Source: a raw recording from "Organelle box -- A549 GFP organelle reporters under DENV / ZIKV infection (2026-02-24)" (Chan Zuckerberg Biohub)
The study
Live A549 human lung adenocarcinoma cells, each well carrying one GFP-tagged organelle marker, were imaged in 3D every 6 hours on a spinning-disk confocal in two uninfected replicate wells, a Dengue-virus well and a Zika-virus well. The collection allows organelles to be compared across these conditions.

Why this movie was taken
It is an uninfected control field from well A5, one of 17 control fields with this marker (wells A5 and B5). Left panel: GFP-tagged RAB11A, a marker for recycling endosomes, as the archive's maximum projection, which may not span the cells' whole depth. Right panel: label-free phase of the same field, one plane. There are only 4 frames, at 0, 6, 12 and 18 h after the first; 0.352 µm per pixel. Fluorescence is reduced in size and shown at gamma 0.7 with fixed contrast; the brightest parts can saturate. Bleaching, drift and focus are not corrected. Cells can move, divide or detach unseen between frames. The virtual-stain nucleus and membrane channels are not shown. Nobody chose this field for what it shows, so it may be uneventful.

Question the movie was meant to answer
Without virus, how do the RAB11A signal and the cells look over 18 h, and does anything change?

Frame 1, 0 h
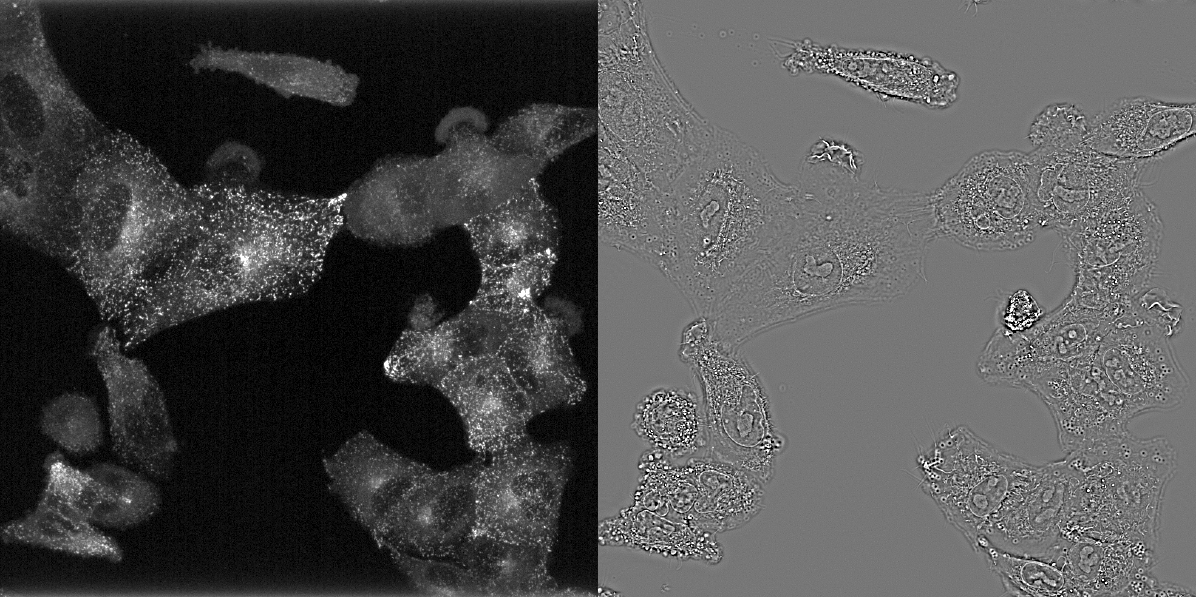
These A549 lung carcinoma cells are recycling internalised membrane, and GFP-RAB11A marks the endosomes that do it. In its GTP-bound form RAB11A sits on these vesicles, and in its GDP-bound form it can be extracted to the cytosol. In other cells, dynein gathers recycling endosomes near the centrosome, while kinesins and myosin V carry them outward, returning receptors and integrins to the surface. This uninfected well gives the baseline against which Dengue or Zika effects would be judged.

At 0 h the cells form loose islands with open substrate between them, and most are spread, with clear nuclei and nucleoli in phase. The large flat cell at the centre shows both ends of the route: hundreds of puncta out to its margins and a dense cluster beside the nucleus, probably the pericentrosomal recycling compartment. RAB11A also concentrates at its tip touching a rounder neighbour and at the free corner of another cell, perhaps sites of membrane delivery, though thick or folded edges would also brighten a projection.

The rounder neighbours show mostly haze, with about a third as many resolved puncta per area (roughly 5 against 16 per 100 µm²). They may hold more cytosolic RAB11A or express less, or their endosomes may lie outside the projected depth. Crescents at a few free cell margins carry haze but almost no puncta, and phase shows wrinkled ridges on some, so they are probably ruffling protrusions that endosomes have barely entered. A small coarse body against the right-hand island is probably a dying cell or fragment.

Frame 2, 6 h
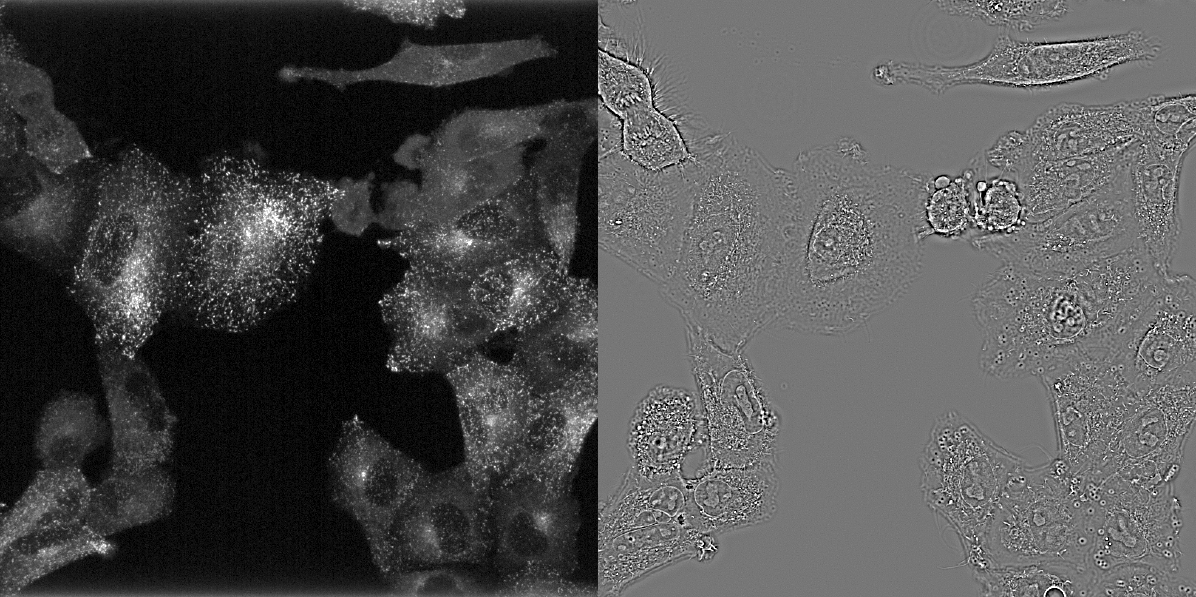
The cells have been migrating and reshaping, yet each largely keeps its own RAB11A pattern: in many, a cluster beside the nucleus plus scattered peripheral puncta. The central flat cell has lost its elongated corner and become a broader fan. Its cluster is larger and its neighbour's endosomes now crowd toward a tapered end, probably because microtubules and the centrosome reposition as cells move, although focus could contribute.

The RAB11A-rich tip and free corner seen at 0 h are weaker, and smaller spots sit at other edges. If these mark membrane delivery, the sites are temporary. The right-hand island has filled most of its open outer side, probably with cells from beyond the field, while a small new gap has opened within it. The solitary upper cell has probably crawled about 55 µm and lengthened from about 60 to 95 µm, with its thin tail trailing toward where it came from, as a slowly releasing rear would.

At the upper left, two compact, abutting cells bear fine retraction fibres, suggesting daughters respreading after an unseen division. Two small, rough, blebbing cells beside the fan may be another pair, or dying. They sit where the hazy, rounder neighbour lay at 0 h and are just as hazy, which favours its having divided. The upper-left pair is mainly hazy too.

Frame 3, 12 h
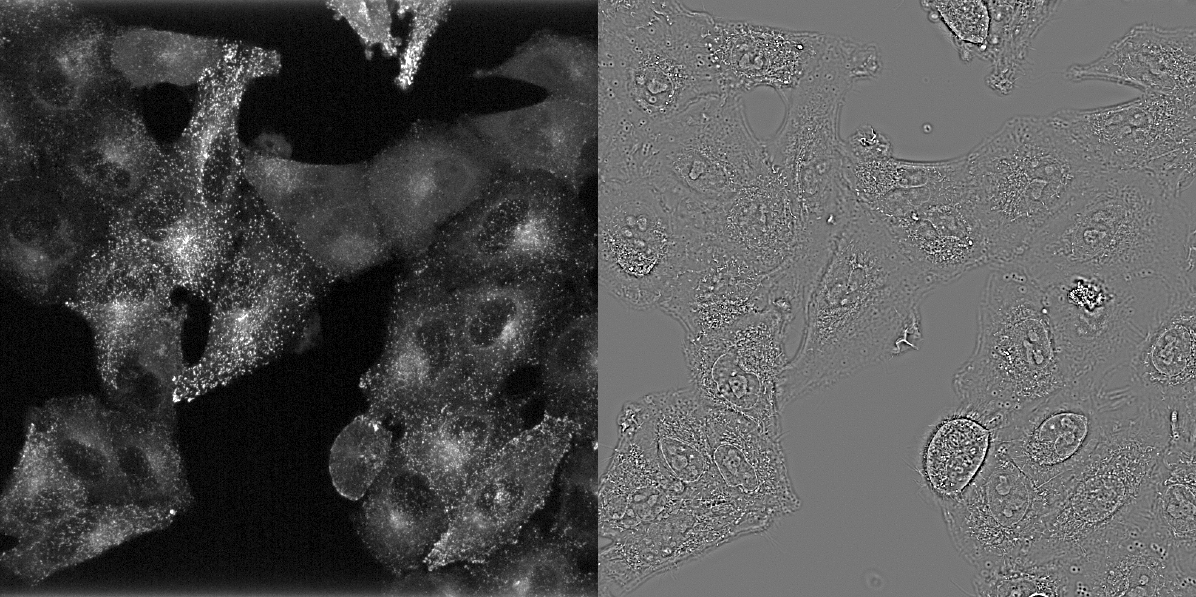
The cells have gone on migrating and spreading, joining islands that were separate, while their RAB11A recycling system stays intact. Cover has risen from about 58% to 74% of the field. Puncta-rich cells are pushing in from beyond the upper border, one with a narrow, RAB11A-rich process, so arrival adds to the filling.

Flat, hazy cells now bridge the gap where the small rough pair sat at 6 h, so that pair was more probably respreading daughters than dying cells, though six hours unseen leaves identities uncertain. The compact upper-left pair is also gone, replaced by spread cells. The bridging cells remain hazy even when flat, with only a soft glow near the nucleus, so rounding alone does not explain the haze. Their diffuse signal is about as strong as that between the puncta of puncta-rich cells, so a smaller endosome-bound share of RAB11A fits better than lower expression alone, though thickness and autofluorescence could mislead.

Next to them, several puncta-rich cells occupy the fan's former area, perhaps including its progeny. They keep juxtanuclear clusters and scattered peripheral endosomes, with RAB11A crowding at one pointed end, perhaps a new delivery or retraction site. In the right island, a smooth, rounded cell has mainly diffuse RAB11A with a few central spots and shows no clear nucleus, so it is probably in or near mitosis. A rough body there, with no matching RAB11A signal, is probably debris.

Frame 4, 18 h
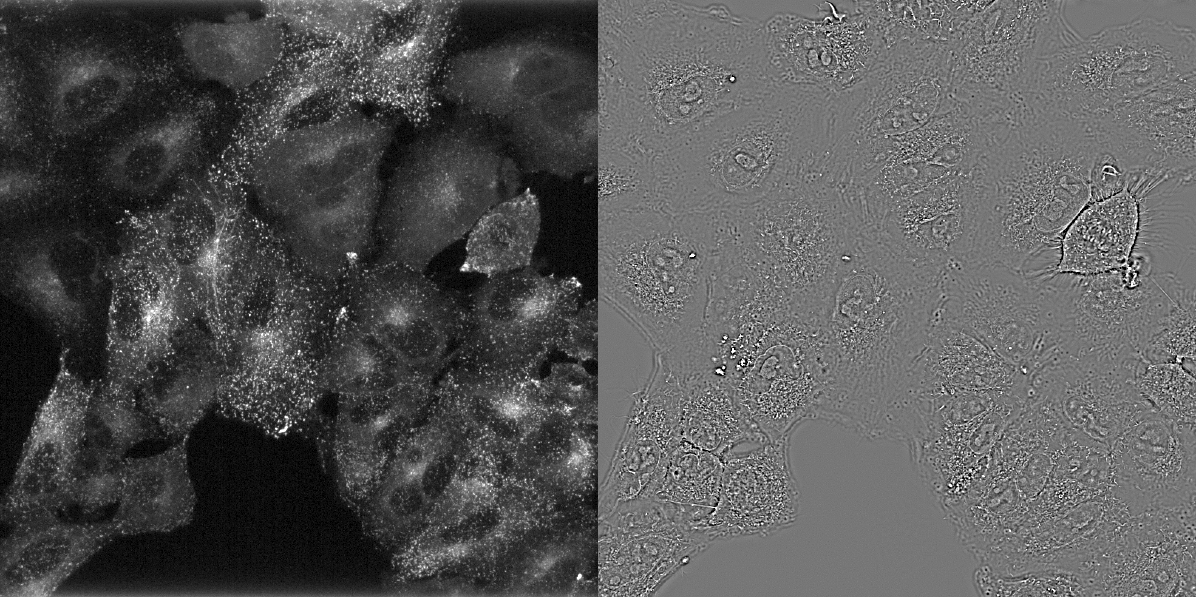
The A549 islands have merged into a nearly continuous sheet by spreading and migrating, probably with some division, while RAB11A recycling keeps its basic layout. Cover has risen from about 74% to 87% of the field. Puncta-rich cells have spread in from the upper border and, with hazy cells, cover most of the open substrate above the former bridge, leaving one main gap below. Puncta-rich and hazy cells lie side by side yet stay distinct, so contact and crowding have not evened out their RAB11A patterns.

Fine RAB11A strands now fan through one juxtanuclear cluster in the puncta-rich group, the longest traceable for about 20 µm. Rab11A-positive endosomal tubules that reach from the nucleus toward the cell edge are known in HeLa cells overexpressing the kinesin KIF13A (PMC9081326). Here the strands may be such tubules or vesicles lined up along microtubules, although membrane folds where neighbouring cells overlap could look similar. Small RAB11A-rich patches have appeared where the islands meet, perhaps delivery sites or leftover retracting edges.

The rounded cell in the right island is gone and flat cells occupy its place, which fits a completed mitosis. Farther up, a compact cell with retraction fibres is either pulling in or respreading. Over 18 h this control shows movement, spreading and probable division, with no lasting, field-wide redistribution of RAB11A: puncta per covered area fall only about 10%.

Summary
RAB11A recycling endosomes carry internalised membrane back to the cell surface. In other cells, dynein gathers them near the centrosome, and kinesins and myosin V carry them outward. At 0 h, spread A549 cells in loose islands show both arms of this traffic: a cluster beside the nucleus and puncta out to the margins, while some neighbours are mostly hazy. By 6 h the cells have migrated and reshaped. The central cell has become a broad fan with a larger cluster, and RAB11A has weakened at the tip and corner that were rich in it at 0 h. A small rough, hazy pair now sits where a hazy cell lay, probably its daughters. By 12 h, flat hazy cells bridge the islands there, puncta-rich cells are entering from the upper border, and a smooth rounded cell is probably in or near mitosis. By 18 h, flat cells occupy that cell's place and the islands form a nearly continuous sheet with one main gap. Arrival from outside and probable division both contribute to the filling. Throughout, RAB11A keeps its basic layout.

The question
This movie answers partly. All four frames show viable, motile cells with a juxtanuclear RAB11A cluster and scattered puncta in many of them, alongside persistently hazy cells. What changes is cell shape, position and coverage, which rises from about 52% to 87% of the field, along with cluster size and the sites of edge enrichment. I see no lasting, field-wide loss, dispersal or collapse of RAB11A: resolved puncta per covered area fall only from about 8.6 to 7.7 per 100 µm². Three other control fields, from both wells, fill in the same way, with puncta density changing by no more than about 15%. Six-hour gaps hide divisions and leave most identities uncertain. Uncorrected bleaching and focus, slight saturation and limited projection depth prevent reading brightness as RAB11A amount. Four fields still give only a rough control range, and crowding must be matched before comparing infected wells.

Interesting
First, hazy and puncta-rich cells persist side by side, and hazy cells often adjoin one another in every frame. Hazy cells have about a third or less of the resolved puncta density, yet their diffuse signal matches that between the puncta of their neighbours. This favours a smaller endosome-bound share over lower expression alone, though thickness and autofluorescence could mislead. I am confident of the mixture, but not of its cause or inheritance. Lineage tracking every 10 minutes, total RAB11A staining and photobleaching recovery would test it.

Second, RAB11A-rich points change place: the tip and free corner at 0 h, a pointed end at 12 h, and small margin patches plus corners of the compact cell at 18 h. They could be delivery sites or retracting edges; confidence is low to moderate. Fast imaging with a membrane marker and an integrin-recycling assay would separate these from folds.

Third, fine strands cross a juxtanuclear cluster at 18 h, the longest traceable for about 20 µm. They may be tubular endosomes, vesicles along microtubules or folds where cells overlap; confidence is low. Super-resolution imaging with microtubule and membrane labels, then nocodazole, would test this.

